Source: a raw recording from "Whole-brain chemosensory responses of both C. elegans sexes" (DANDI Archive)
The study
Adult C. elegans hermaphrodites and males (NeuroPAL strain with GCaMP6s in all neuronal nuclei) are held in the U-shaped trap of a microfluidic chip. Food, pheromone, odour, salt, osmotic and toxic cues flow past the nose in random order, each for 15 s followed by 45 s of buffer, to compare responses across the brain between the sexes.

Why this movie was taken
It is one recording of many, not chosen for what it shows and possibly uneventful. One adult hermaphrodite (20220427_h6) receives isoamyl alcohol 1:100, a strong odour, from 15.0 to 30.1 s, with buffer before and after; this is its first presentation in the recording. Left panel: whole field, head on the right (nose up), tail on the left, mid-body out of view; green is GCaMP6s (brighter means more calcium), magenta a calcium-insensitive red marker of neuronal nuclei. Small specks along the body can be gut autofluorescence. Right panel: the same head enlarged 2x, GCaMP6s alone in gray. Spinning-disk confocal, maximum projection of 23 planes, so depth is lost; 160 frames, about 0.38 s apart, 0 to 59.77 s; 0.4 µm per pixel (left panel). Fixed contrast; motion and bleaching uncorrected.

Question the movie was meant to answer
Does GCaMP6s brightness in head or tail nuclei change around odour delivery or removal, and if so where and when?

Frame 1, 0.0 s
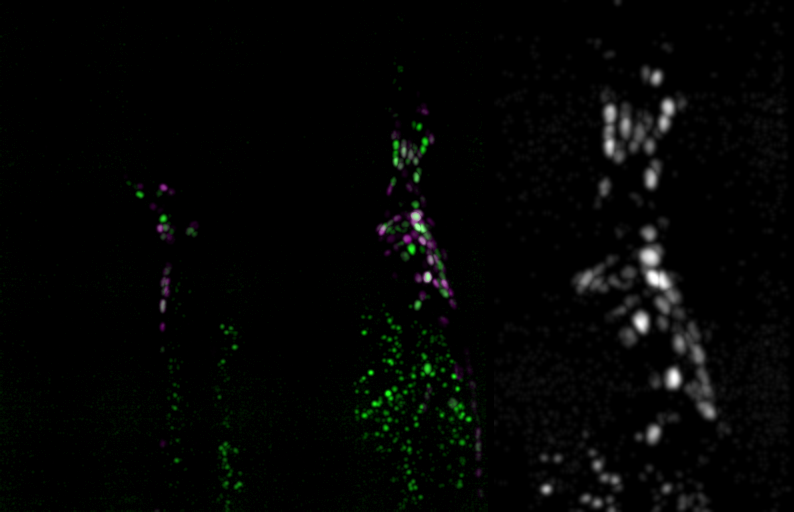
This is an adult hermaphrodite's nervous system, 302 neurons in all, with its head and tail ganglia in view. Nuclei of the anterior ganglion surround the front of the pharynx. Behind a sparser zone, where the nerve ring's mostly nucleus-free neuropil probably lies, are the crowded ganglia that house most amphid sensory neurons and interneurons. A file of nuclei trails back along one side, probably the retrovesicular ganglion leading into the ventral cord. The smaller tail cluster should include the phasmid sensory neurons, and the many specks behind the head are probably gut granules.

Amphid neurons sample chemicals through cilia at the nose and signal to interneurons in the ring. In other work, 1% isoamyl alcohol inhibits AWC and AWB, which rebound on removal, and excites ASH and AWA [PMC8600271]. The experiment therefore probes both onset and offset, with opposite signs expected in different cells. GCaMP6s in nuclei reports this with some delay, because calcium must spread from the cytoplasm.

The worm is now in buffer, 15 s before odour. A few nuclei behind the ring are brightest and many neighbours are dim, but reporter expression differs between cells, so one frame gives a baseline, not a measure of activity.

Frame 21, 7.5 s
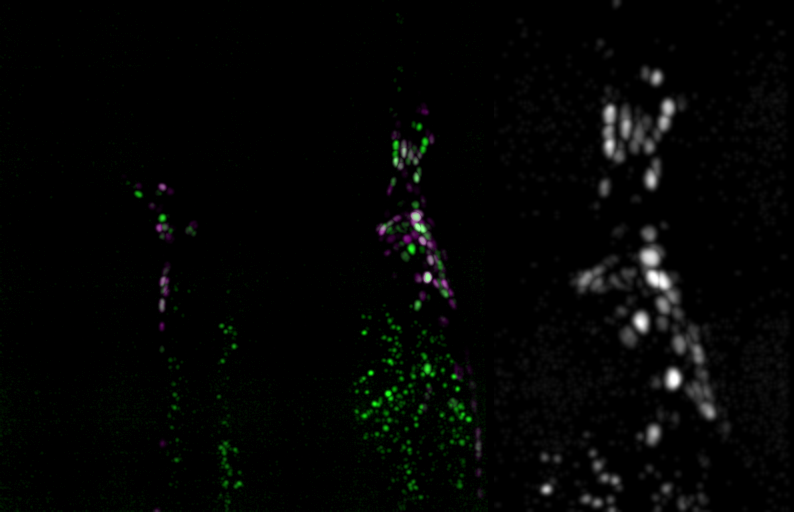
The worm's nervous system rests in buffer, with most neurons holding their calcium level and only a few drifting on their own. The brightest nuclei behind the nerve ring, most of the anterior ganglion and the file along the ventral side keep nearly the same GCaMP6s brightness. Two dim cells do not. A small nucleus just headward of the isolated bright cell behind the ring loses more than half its signal by 7.5 s, and one nucleus in the file leading forward from the tail roughly doubles. The tail slides slightly, but its other nuclei keep their level once that slide is allowed for, so both changes are probably spontaneous activity.

The steadiness of the brightest nuclei fits either stable calcium or high reporter expression; brightness alone cannot separate these. Many C. elegans neurons signal with graded voltage changes and can hold a tonic calcium level. In other whole-brain recordings, restrained worms also show anti-correlated forward and backward populations, such as RME and AVA, that change over long periods [PMC13661047]. No such switch among the brightest nuclei is visible here, though 7.5 s may be too short to catch one.

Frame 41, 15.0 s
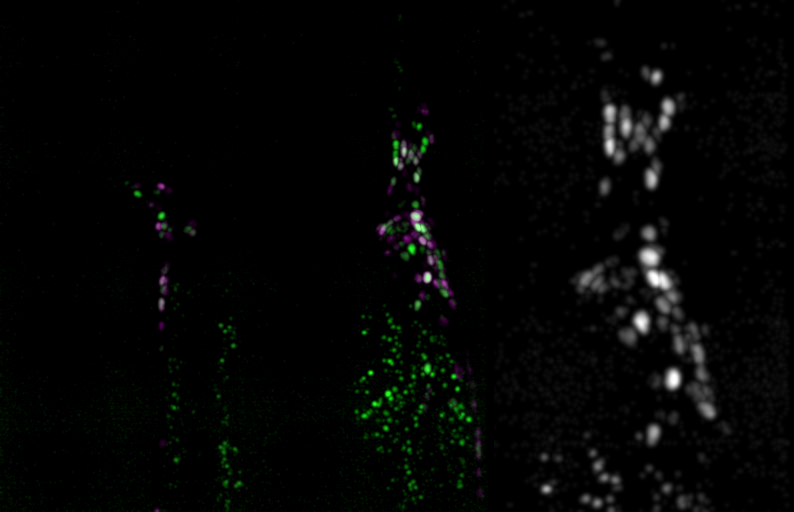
The worm's nervous system stays in its resting state through the last half of the buffer period, apart from small spontaneous events in the tail. The brightest nuclei behind the ring, the anterior ganglion and the ventral file all enter odour onset at about the GCaMP6s levels they have held so far. In the tail, one nucleus of the small group beside the main cluster brightens abruptly at about 13.5–14 s and begins to fade by 15.0 s. Its neighbours stay put, so this is probably a spontaneous calcium transient. It starts more than a second before the valve opens, and cannot be a response to odour.

With nearly 15 s and still no coordinated change among the brightest nuclei, this worm has probably remained in one network state, though slow or small drifts could escape notice. The dim nucleus headward of the isolated bright cell has settled at a low level.

The odour valve opens only now, so this frame cannot yet show a response. Fluid must reach the cilia, and calcium must then rise or fall in the cell body and nucleus. AWC or AWB inhibition would appear as dimming, which is harder to detect than an ASH- or AWA-like rise.

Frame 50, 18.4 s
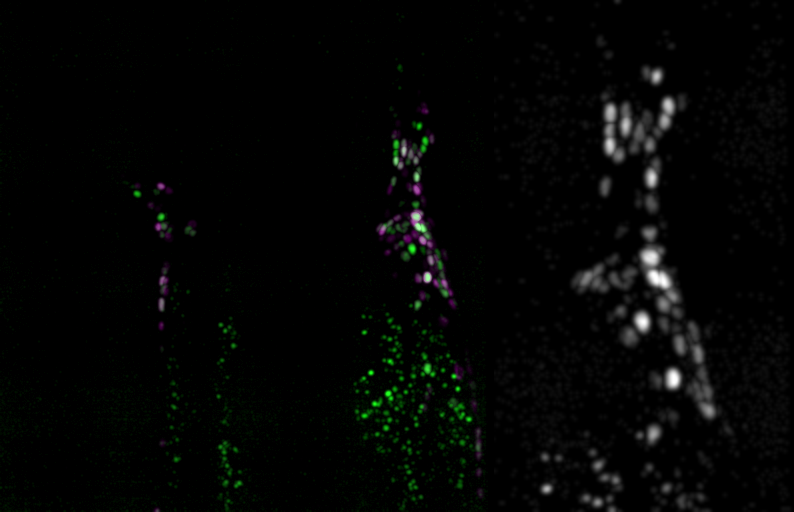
The worm answers the odour within 3.4 s of valve opening, through a strong response in one head neuron. Its nucleus lies in the sparse zone between the anterior ganglion and the crowded ganglia. GCaMP6s there sits at background through the buffer period, emerges at about 16.5 s, and climbs by 18.4 s to roughly three quarters of what its steepening rise suggests will be a high level. Allowing about a second for fluid to arrive, this is the delay expected of an odour-evoked calcium entry.

The marker described as calcium-insensitive rises in the same nucleus, and proportionally even more. Movement into focus would explain that, but nuclei within about 6 µm on either side keep their place and change far less. Movement is therefore unlikely; the two detection channels probably share light, or are labelled the wrong way round. Either way, this cell's signal follows the odour.

The excitatory sign would suit ASH or AWA, both excited by 1% isoamyl alcohol in other work [PMC8600271], but the position does not settle its identity, and a downstream neuron is possible. The other bright nuclei and the tail show no comparable change, so the response is selective rather than brain-wide.

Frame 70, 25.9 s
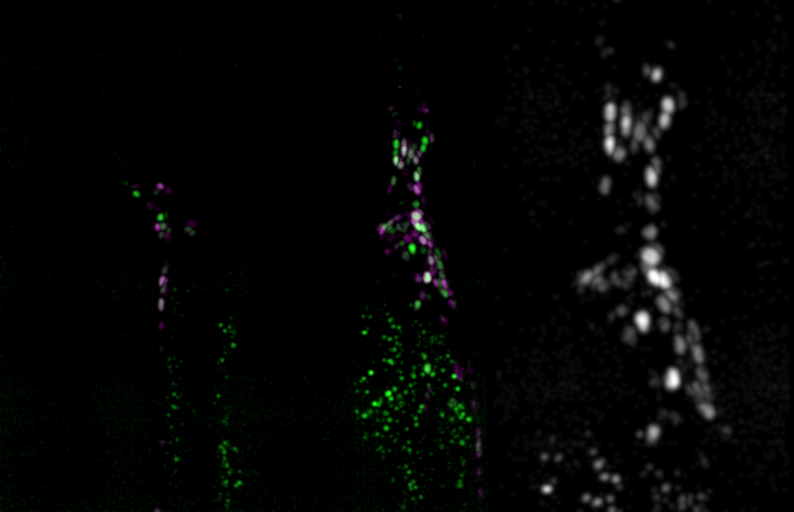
About 11 s into the odour, the sparse-zone neuron holds a sustained calcium response while most of the head stays unchanged. Its GCaMP6s signal reaches a plateau by about 21 s and remains there at 25.9 s with only frame-to-frame flicker. A plateau that lasts as long as the stimulus suggests a cell that reports the continued presence of odour and adapts little over this time. A passing head movement would not produce it: the whole head slides only about 0.3 µm, and neighbouring nuclei do not rise and hold in the same way.

The brightest nuclei behind the ring lose only about a tenth of their signal, gradually enough for bleaching, small focus changes or slow activity to explain. The tail shows no step timed to the odour.

Dim nuclei beside the bright cells behind the ring flicker, with brief dips around 21 s and at 25.9 s, but these are no larger than their normal variation and are no evidence of odour inhibition. No clear AWC- or AWB-like fall is seen. A neuron that is already dim in buffer has little room to darken, so such inhibition could pass unnoticed; odour removal will test for a rebound.

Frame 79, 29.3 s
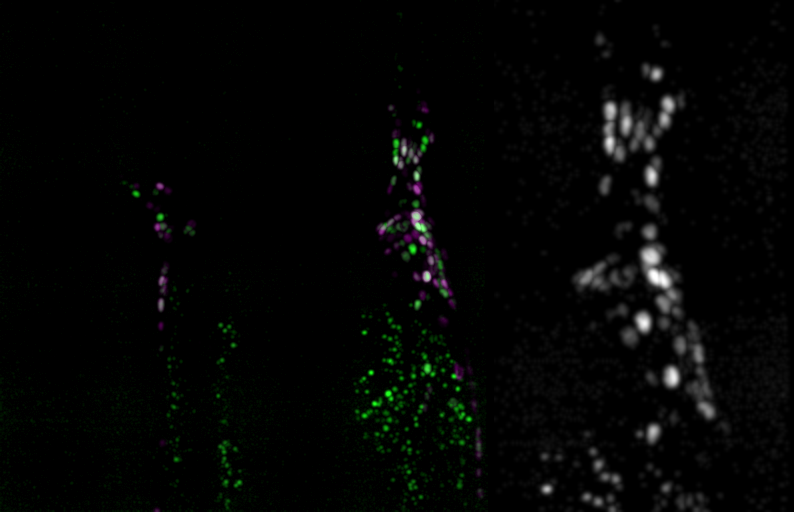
The sparse-zone neuron keeps its raised calcium to the end of the odour pulse, less than a second before the valve closes. Its GCaMP6s signal is flickering, and the single frame at 29.3 s is low, but it remains far above its buffer level, and the accompanying marker signal is still near its plateau. The response has thus lasted about 12 s with little adaptation, as expected of a tonic on-response.

Elsewhere the nervous system stays quiet. The dim nuclei beside the bright cells behind the ring return to their usual level at 26.3 s and keep flickering around it, so no sustained inhibition can be read from them. The brightest nuclei and the tail cluster show no sharp change, and no second nucleus joins the on-response at a similar strength, although overlapping nuclei in the projection could hide one.

The selectivity matters: a strong odour at the nose need not drive the whole brain, and here it engages very few visible cells. An odour-inhibited neuron such as AWC or AWB may already have been too dim to show a fall, so removal remains the better test, because such a cell should rebound.

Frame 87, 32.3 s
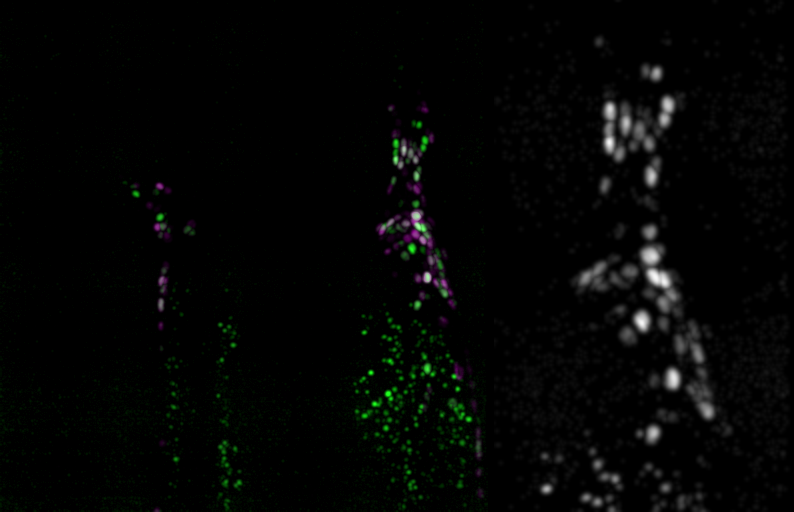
Odour removal switches the response over: the on-responding neuron falls while other neurons begin to rise. The sparse-zone nucleus starts losing GCaMP6s signal at about 31 s and is down to roughly a quarter of its plateau by 32.3 s. Having risen after arrival and fallen after removal, it behaves as an odour-activated cell should, while its neighbours stay in place.

Two off-responses start almost together, 1.1–1.5 s after the valve closes. A dim nucleus between the lateral group and the bright cells begins at about 31.6 s and has nearly doubled by 32.3 s. Another, just behind the brightest pair, begins at about 31.2 s and becomes visible from near background. A nucleus in the lateral group also brightens, by about half.

This is the timing expected of a rebound. In other work, removal of isoamyl alcohol evokes inward current in AWC after about 1.25 s, and AWB also rebounds from a 1% dose [PMC8600271]. AWC, AWB or neurons they drive are therefore good candidates, though none is identified here. Neither candidate showed a clear fall during odour, probably because each was already dim. Both are still climbing, so the peak is not yet known.

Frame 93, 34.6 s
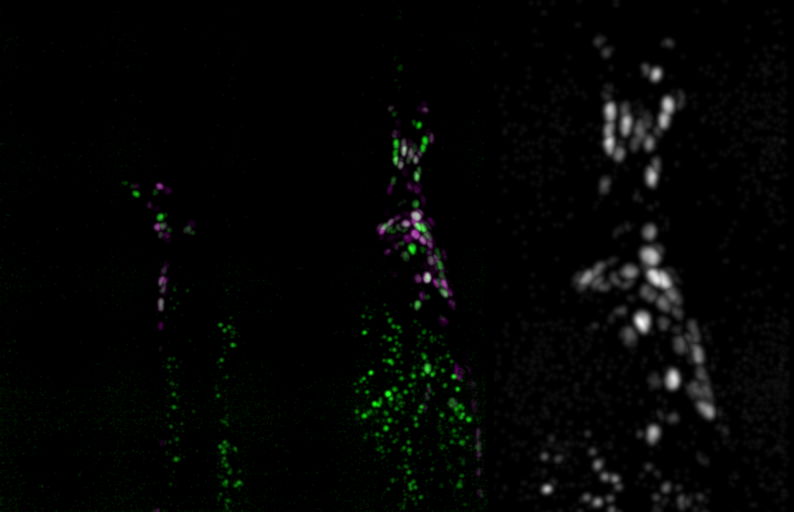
The off-response reaches full strength in the head, 4.5 s after odour removal. The nucleus beside the lateral group climbs to about two and a half times its earlier GCaMP6s level. The one behind the brightest pair, already rising at 32.3 s, becomes several times brighter than before and levels off from about 33.5 s. The sparse-zone nucleus meanwhile falls back to background. A fast rise after removal in cells that did not respond at onset is what a rebound from odour inhibition would produce, as in AWC or AWB, or in neurons they drive. The lateral-group nucleus peaks at about 33.5 s and has already subsided, so it is a weaker candidate.

The marker described as calcium-insensitive rises with GCaMP6s in both cells, while adjacent nuclei keep their place. As at odour onset, this fits shared or exchanged channels better than movement.

A wider change also begins. Several of the brightest nuclei behind the ring lose about a fifth of their signal between odour removal and 34.6 s, while the isolated bright cell between them holds steady. Such a selective fall is not simple bleaching or a focus shift, and suggests that interneuron activity is starting to change together after the odour ends.

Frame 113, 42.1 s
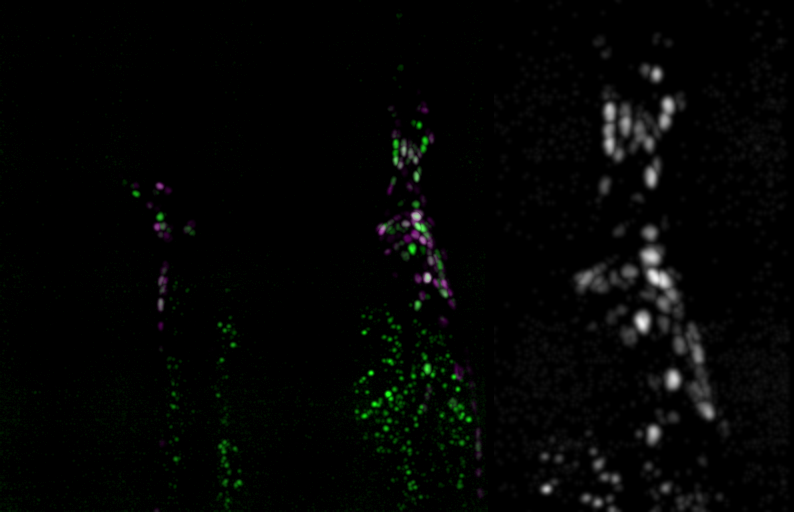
The off-response now decays while a slower change passes through the wider head network. The nucleus behind the brightest pair has lost about half its rise by 39 s, and the one beside the lateral group falls more slowly, to a little over half its rise by 42.1 s. This smooth decay over many seconds resembles calcium clearing after a rebound and is unlike a nucleus jumping in and out of focus.

Several of the brightest nuclei behind the ring, and one near the back of the anterior ganglion, reach a minimum together at about 36–39 s and then brighten. The dip is about a quarter to a third below the late-odour level in the brightest ones. The isolated bright cell and much of the anterior ganglion stay steady, so neither focus nor bleaching explains it. A shared switch among interneurons is the likelier reading, perhaps a change in command state, set off by odour removal or merely coinciding with it.

The faint signal now in the sparse zone comes from another nucleus about 3 µm away, dimly present before the odour as well. The on-responding nucleus itself stays at background, which strengthens its link to the odour.

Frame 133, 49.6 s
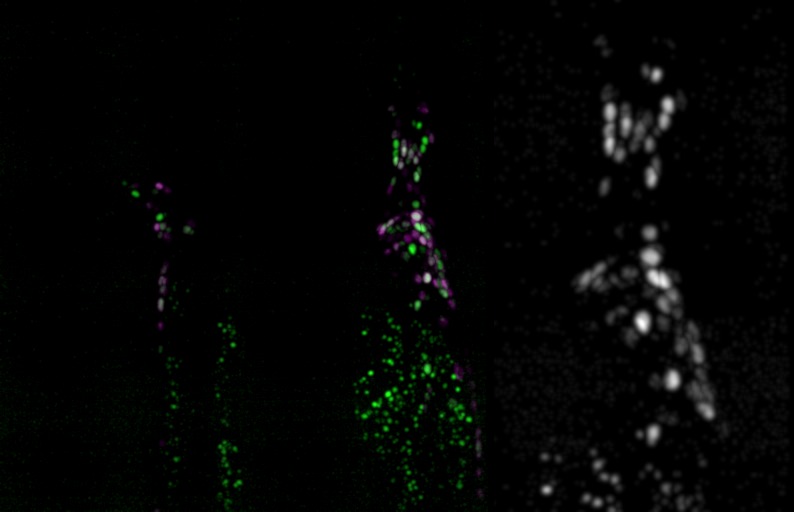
The off-response ends, and activity in the wider head network continues without any change of stimulus. The nucleus beside the lateral group returns to its pre-removal GCaMP6s level by about 49 s, and the one behind the brightest pair has lost most of its rise.

The brightest nuclei behind the ring that dipped after odour removal recover to a shared high at about 46–47 s, still below their starting level, and fall again by 49.6 s. In the opposite direction, a small nucleus headward of the isolated bright cell doubles between about 46 and 49.6 s, and a nucleus in the lateral group brightens again as it did just after removal. The isolated bright cell itself stays steady. Neurons in different places rising and falling against one another, with fixed neighbours between them, point to spontaneous network activity rather than tissue movement. In other restrained worms, anti-correlated AVA and RME populations behave in this broad way [PMC13661047], but these cells are not identified.

The lateral-group nucleus can thus brighten without odour, so its earlier rise may have been coincidental. The on-responding nucleus in the sparse zone stays at background; only its dim neighbour flickers there.

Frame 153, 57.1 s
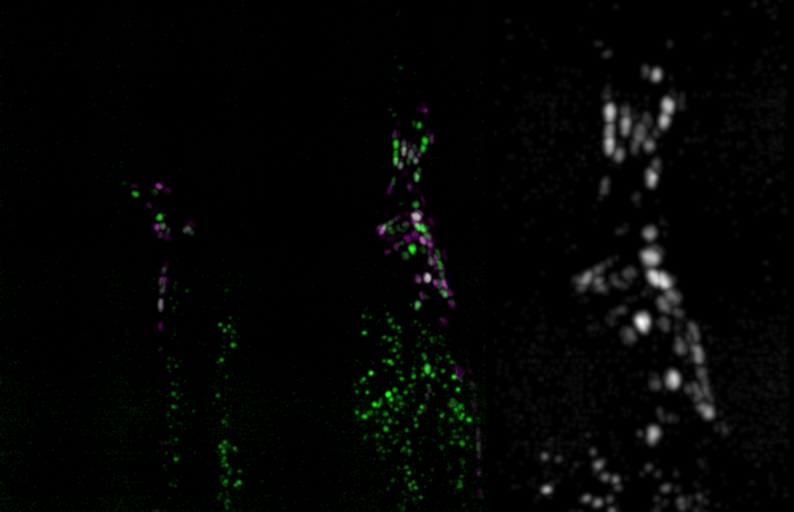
The worm's network goes through a second coordinated dip, more than 20 s after odour removal. Several of the brightest nuclei behind the ring reach their lowest GCaMP6s levels together at about 53–55 s, two of them little more than half their starting brightness, and are rising again by 57.1 s. This comes some 16–17 s after the first dip, although no fluid has changed, so it reflects ongoing internal activity. The isolated bright cell and much of the anterior ganglion remain steady, which argues against bleaching or a whole-head focus shift.

At the same time, one nucleus in the small group beside the main tail cluster brightens from about 51 s, peaks at 53–54 s and is fading by 57.1 s. Its neighbours barely change. Head and tail neurons changing in opposite directions on the same schedule would fit a body-wide motor command state, but one pairing could also be chance.

The small nucleus headward of the isolated bright cell, bright at 49.6 s, subsides by 57.1 s. Both off-responding nuclei lie at or near baseline, and the on-responding one stays at background. With no late return of either pattern, the on- and off-responses remain tied to odour arrival and removal.

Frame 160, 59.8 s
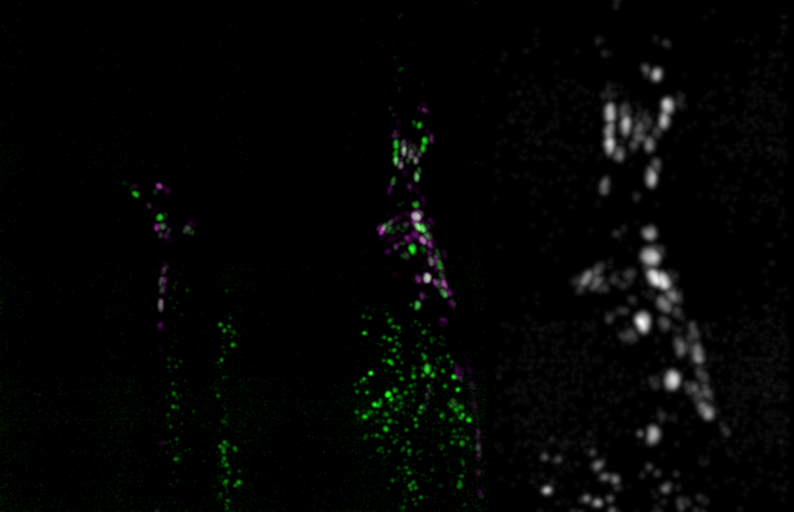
The worm's nervous system ends the recording in buffer, with the odour responses over and the wider network recovering from its second dip. The brightest nuclei behind the ring that fell together at 53–55 s have regained part of their GCaMP6s signal, but the most affected remain about a quarter to a third below their starting level. The tail nucleus that brightened in the same period continues to fade. The isolated bright cell stays steady, so bleaching alone does not explain the loss in the others. Small nuclei beside that cell flicker without a clear trend.

Across this single presentation, isoamyl alcohol evoked a selective response: one sparse-zone neuron active through the odour, and two neurons behind the ring active for several seconds after its removal. That division of labour lets a worm register both the arrival and the loss of an odour. The later coordinated changes may be a downstream effect of removal or spontaneous state switching; their second cycle, with no stimulus, favours an internal source at least in part. Tail neurons showed spontaneous changes but no clear response to odour. Identities and repeats would be needed to name the cells and test reliability.

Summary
In this worm, amphid neurons sample fluid through cilia at the nose and pass signals to interneurons through the nerve ring; GCaMP6s in nuclei reports the resulting calcium with some delay. In buffer (0–15.0 s), the brightest nuclei behind the ring held nearly steady, while a few dim head and tail cells drifted spontaneously. During isoamyl alcohol (15.0–30.1 s), one sparse-zone nucleus rose from background at about 16.5 s, reached a plateau by about 21 s and held it until removal, then fell to half by 32 s and stayed at background. From 31.2–31.6 s, two other nuclei rose: one beside the lateral group, to about two and a half times its earlier level with half its rise left at about 42 s, and one behind the brightest pair, which decayed faster. After removal, several of the brightest nuclei also dipped together at about 36–39 s, recovered by 46–47 s and dipped again at 53–55 s, when one tail nucleus brightened. A selective odour response was thus followed by slower, coordinated network activity.

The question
Yes: GCaMP6s brightness changes in the head around both delivery and removal. The sparse-zone nucleus is an on-response (half-rise at about 18.0 s), and the nuclei beside the lateral group and behind the brightest pair are off-responses (half-rise at about 32.3 s). Movement is an unlikely cause: the head slides only about 0.3 µm, neighbouring nuclei keep their place, and each response is a rise or fall of one nucleus rather than a displacement. Tail nuclei show spontaneous transients at about 14 s and 53–54 s, but no clear response to odour. No cell is identified and this is a single presentation. Inhibition during odour was not seen, possibly because the candidate cells were already dim.

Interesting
1. The on-response and off-responses are carried by different cells. In other work, 1% isoamyl alcohol excites ASH and AWA and inhibits AWC and AWB, which rebound on removal; the AWC rebound current starts after about 1.25 s [PMC8600271]. The off-responses match this delay, so AWC, AWB or their targets are plausible. I am fairly confident that the responses are real, but not of identities. NeuroPAL colours and repeated presentations would test both.

2. The marker described as calcium-insensitive rises and falls with GCaMP6s in all three responding cells, by larger factors, and a salt recording from the same dataset also shows marker changes timed to the stimulus. A true reference should not do this. The channel labels may be exchanged, with some calcium signal spilling into the other channel. This is a guess; if it is right, steady GCaMP6s brightness partly reflects expression, and dividing by the marker would mislead. The raw channel records would settle it.

3. Two coordinated dips about 16–17 s apart, while other bright nuclei stay steady, argue against bleaching. They resemble switching between anti-correlated command populations such as AVA and RME [PMC13661047], but could be triggered or spontaneous. Recordings with buffer-to-buffer switches would separate these.

